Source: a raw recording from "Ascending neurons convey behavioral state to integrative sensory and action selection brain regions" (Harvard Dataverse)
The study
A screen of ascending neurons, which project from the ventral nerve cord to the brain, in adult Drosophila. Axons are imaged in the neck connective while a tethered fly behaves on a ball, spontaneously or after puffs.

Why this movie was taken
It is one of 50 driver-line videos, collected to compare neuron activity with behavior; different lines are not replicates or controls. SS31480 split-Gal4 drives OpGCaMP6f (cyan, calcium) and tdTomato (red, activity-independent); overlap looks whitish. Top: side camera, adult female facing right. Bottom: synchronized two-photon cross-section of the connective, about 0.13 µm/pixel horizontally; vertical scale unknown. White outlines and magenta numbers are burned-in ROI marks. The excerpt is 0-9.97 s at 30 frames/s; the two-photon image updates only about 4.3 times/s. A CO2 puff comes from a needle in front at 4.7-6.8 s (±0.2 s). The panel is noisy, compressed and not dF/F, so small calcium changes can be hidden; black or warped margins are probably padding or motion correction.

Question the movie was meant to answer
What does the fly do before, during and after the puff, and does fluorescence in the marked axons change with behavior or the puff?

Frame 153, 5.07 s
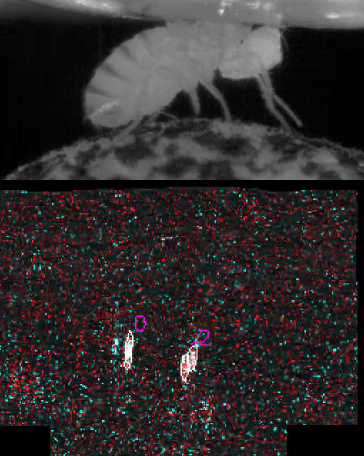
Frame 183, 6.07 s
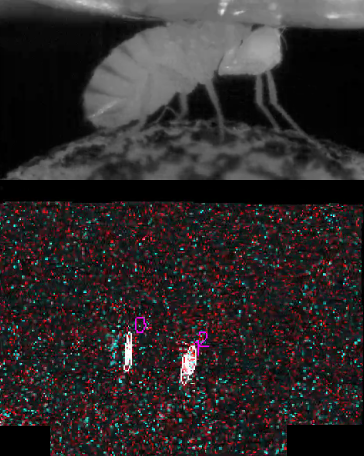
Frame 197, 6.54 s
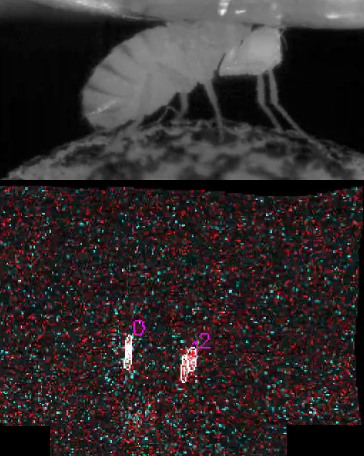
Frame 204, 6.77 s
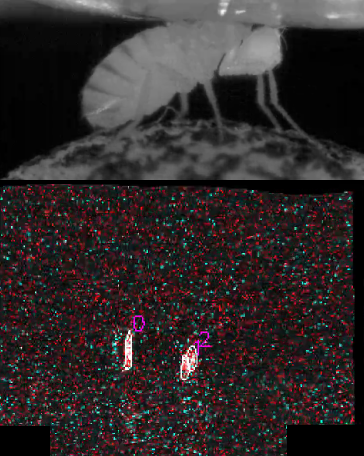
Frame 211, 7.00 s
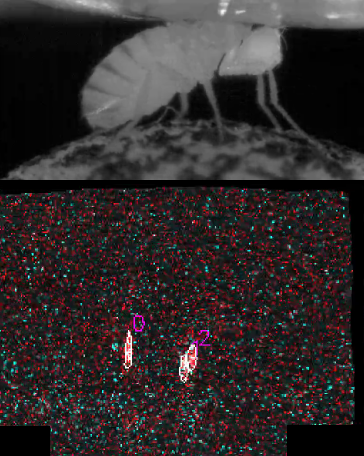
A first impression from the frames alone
One-sided calcium event during the late walk, reversal and turn, over before the gas ends. Seen: OpGCaMP6f in the single axon climbs from about 4.5-4.7 s, is strongest at 5.2-5.6 s, and returns to its earlier level by about 6.8 s. tdTomato does not rise, and the pair on the other side changes little. The ball reverses from about 4.95 s and then moves mostly as in a turn toward the viewed side; it is still from about 5.9 s. The earlier vigorous stepping and the brief restart at 7.17-7.47 s give no similar rise. Inference: a one-sided signal during a turn could be a lateralized turning or backing signal rather than a general walking signal. Puff arrival or the end of the walk could also explain it, and the onset may precede the gas. This is a single event in a noisy panel with clipped bright pixels.

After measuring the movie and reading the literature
One-sided axon calcium rise around a gas puff
In one tethered fly, calcium rose once, for about 1.5 seconds, in a nerve fibre mainly on one side of the neck as a gas puff began and the fly walked forward, swerved, briefly reversed and stopped, so the cause cannot be told.

The cause cannot be tested here: the excerpt holds one puff, one event and one fly of this line, and the four other movies are different lines.

What is seen is a real rise. Inside the outline of the lone axon, OpGCaMP6f goes from 155±17 to 193-220 at 4.93-6.33 s and back to 149 by 6.8 s, while tdTomato does not rise. The window ranks first of 41 circular shifts, for the axon alone and relative to the opposite pair. The background is flat, and the axon's horizontal position is stable. The panel is a compressed, warped and clipped rendering. Clipping shrinks the rise, and the excerpt was chosen from the authors' fluorescence traces, so a large event here is expected by selection. Neither easily makes a green-only rise on one side.

Three details change. The axon is not alone: an unmarked, mainly cyan profile beside it rises from 66 to 112 at its peak, though its whole-window rank is only 4 of 41. The onset is not shown to precede the gas, since values at 4.47-4.7 s match earlier walking. And the opposite pair may rise about 10% in one member, within noise.

The ball fit confirms a short, small reversal at 4.93-5.1 s, then 0.84 rad of net turning toward the viewed side, then stillness. It does not single out a cause. Against a pure turn signal, the largest turn that way (1.52 rad, 0.77-1.17 s) was followed by almost no mean rise, and 4 of 4 such bouts before 4.1 s gave none. But the largest forward bout, the largest left turn and a 1.01 rad right turn all fall within 0.9 s before the rise. So movement before the gas, with indicator lag, also remains open. A sustained gas signal is unlikely because the signal falls while gas flows. A puff-onset transient correlates best, by a narrow margin on one event.

My best guess is a mainly one-sided transient tied to puff onset or the reversal and stop (about 45%), with walking (25%) and turning (20%) as serious rivals.

The source paper's text does not name SS31480, but its Fig. 2 caption implies the line was regressed against behaviour and puffs. It already describes asynchronous turn ANs, puff-responsive ANs and puff-evoked backward walking in other lines. A 2018 paper reported one-sided connective activity during turns in DNa01 descending neurons. What remains is one uncontrolled example of a known kind.

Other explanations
1. Walking, especially strong forward walking, with indicator lag: about 25%. FOR: the largest of 6 forward bouts (0.51 rad, 4.27-4.73 s) comes just before the rise; ROI 0 is higher in early walking than in final rest (155±16 against 131±15). AGAINST: the signal peaks as the fly slows and stays high until 6.33 s, after the ball stops; the other forward bouts are too small (at most 0.21 rad) to test it.
2. Lateralized turn signal: about 20%. FOR: turns toward the viewed side at 4.10-4.43 s (1.01 rad) and 4.93-5.93 s (net 0.84 rad). AGAINST: the largest such turn (1.52 rad, 0.77-1.17 s) was followed by ROI 0 at 167, against 160 before, and the neighbour at 60; 4 of 4 right bouts before 4.1 s gave no rise in the bout means (145-167), though single updates after the largest reached 179 and 185. The largest left turn (0.48 rad) also fell just before the rise.
3. Ball pushing or posture change at stopping: about 5%. Legs bunch under the body around 5.2-5.5 s; not measured.
4. Focus, registration, clipping or compression artefact: about 5%. AGAINST: red and background do not rise, ROI 0's horizontal position is stable (127.9 against 127.8 px), and unclipped pixels in the ring around ROI 0 also rise (46 against 38, sd 4.5).

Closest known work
Nearest: PMC10076225 (opened, passages). SS51046 turn ANs: the pair difference follows ball roll, the ipsilateral axon is more active, pairs are asynchronous. SS36112 puff ANs respond to CO2 or air puffs and not to backward walking, and puffs often evoke brief backward walking. Same: one-sided or puff-linked AN activity in the connective. Different: other lines, repeated events, fitted regressors. Left as new: only that one SS31480 axon and an unmarked neighbour rise once, mainly on one side, around a puff.
PMC6197219 (opened, passages): left or right DNa01 events accompany leftward or rightward turns (events from 4 flies). Same imaging site and lateralization; descending neurons, no puff test there.
PMC12778575 and PMC12279373 (not opened, abstracts only): descending neurons that predict steering.

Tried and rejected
A ball-flow search limited to 8 px saturated; replaced by a rotation fit, which fits better than pure yaw or pure pitch. Fixed-box means were contaminated by outlines and two misregistered updates; replaced by interior masks. The permutation test in a check (p<0.001 for ROI 0) ignores autocorrelation; replaced by circular shifts. My first argument that turning during the event was small was wrong: it sums to 0.84 rad. My first argument that earlier vigorous walking already rules out a walking signal was also too strong, since the largest forward bout directly precedes the rise. Automatic ROI masks in other movies were too noisy to judge repetition. A literature search for SS31480 returned nothing naming the line in titles or openings.

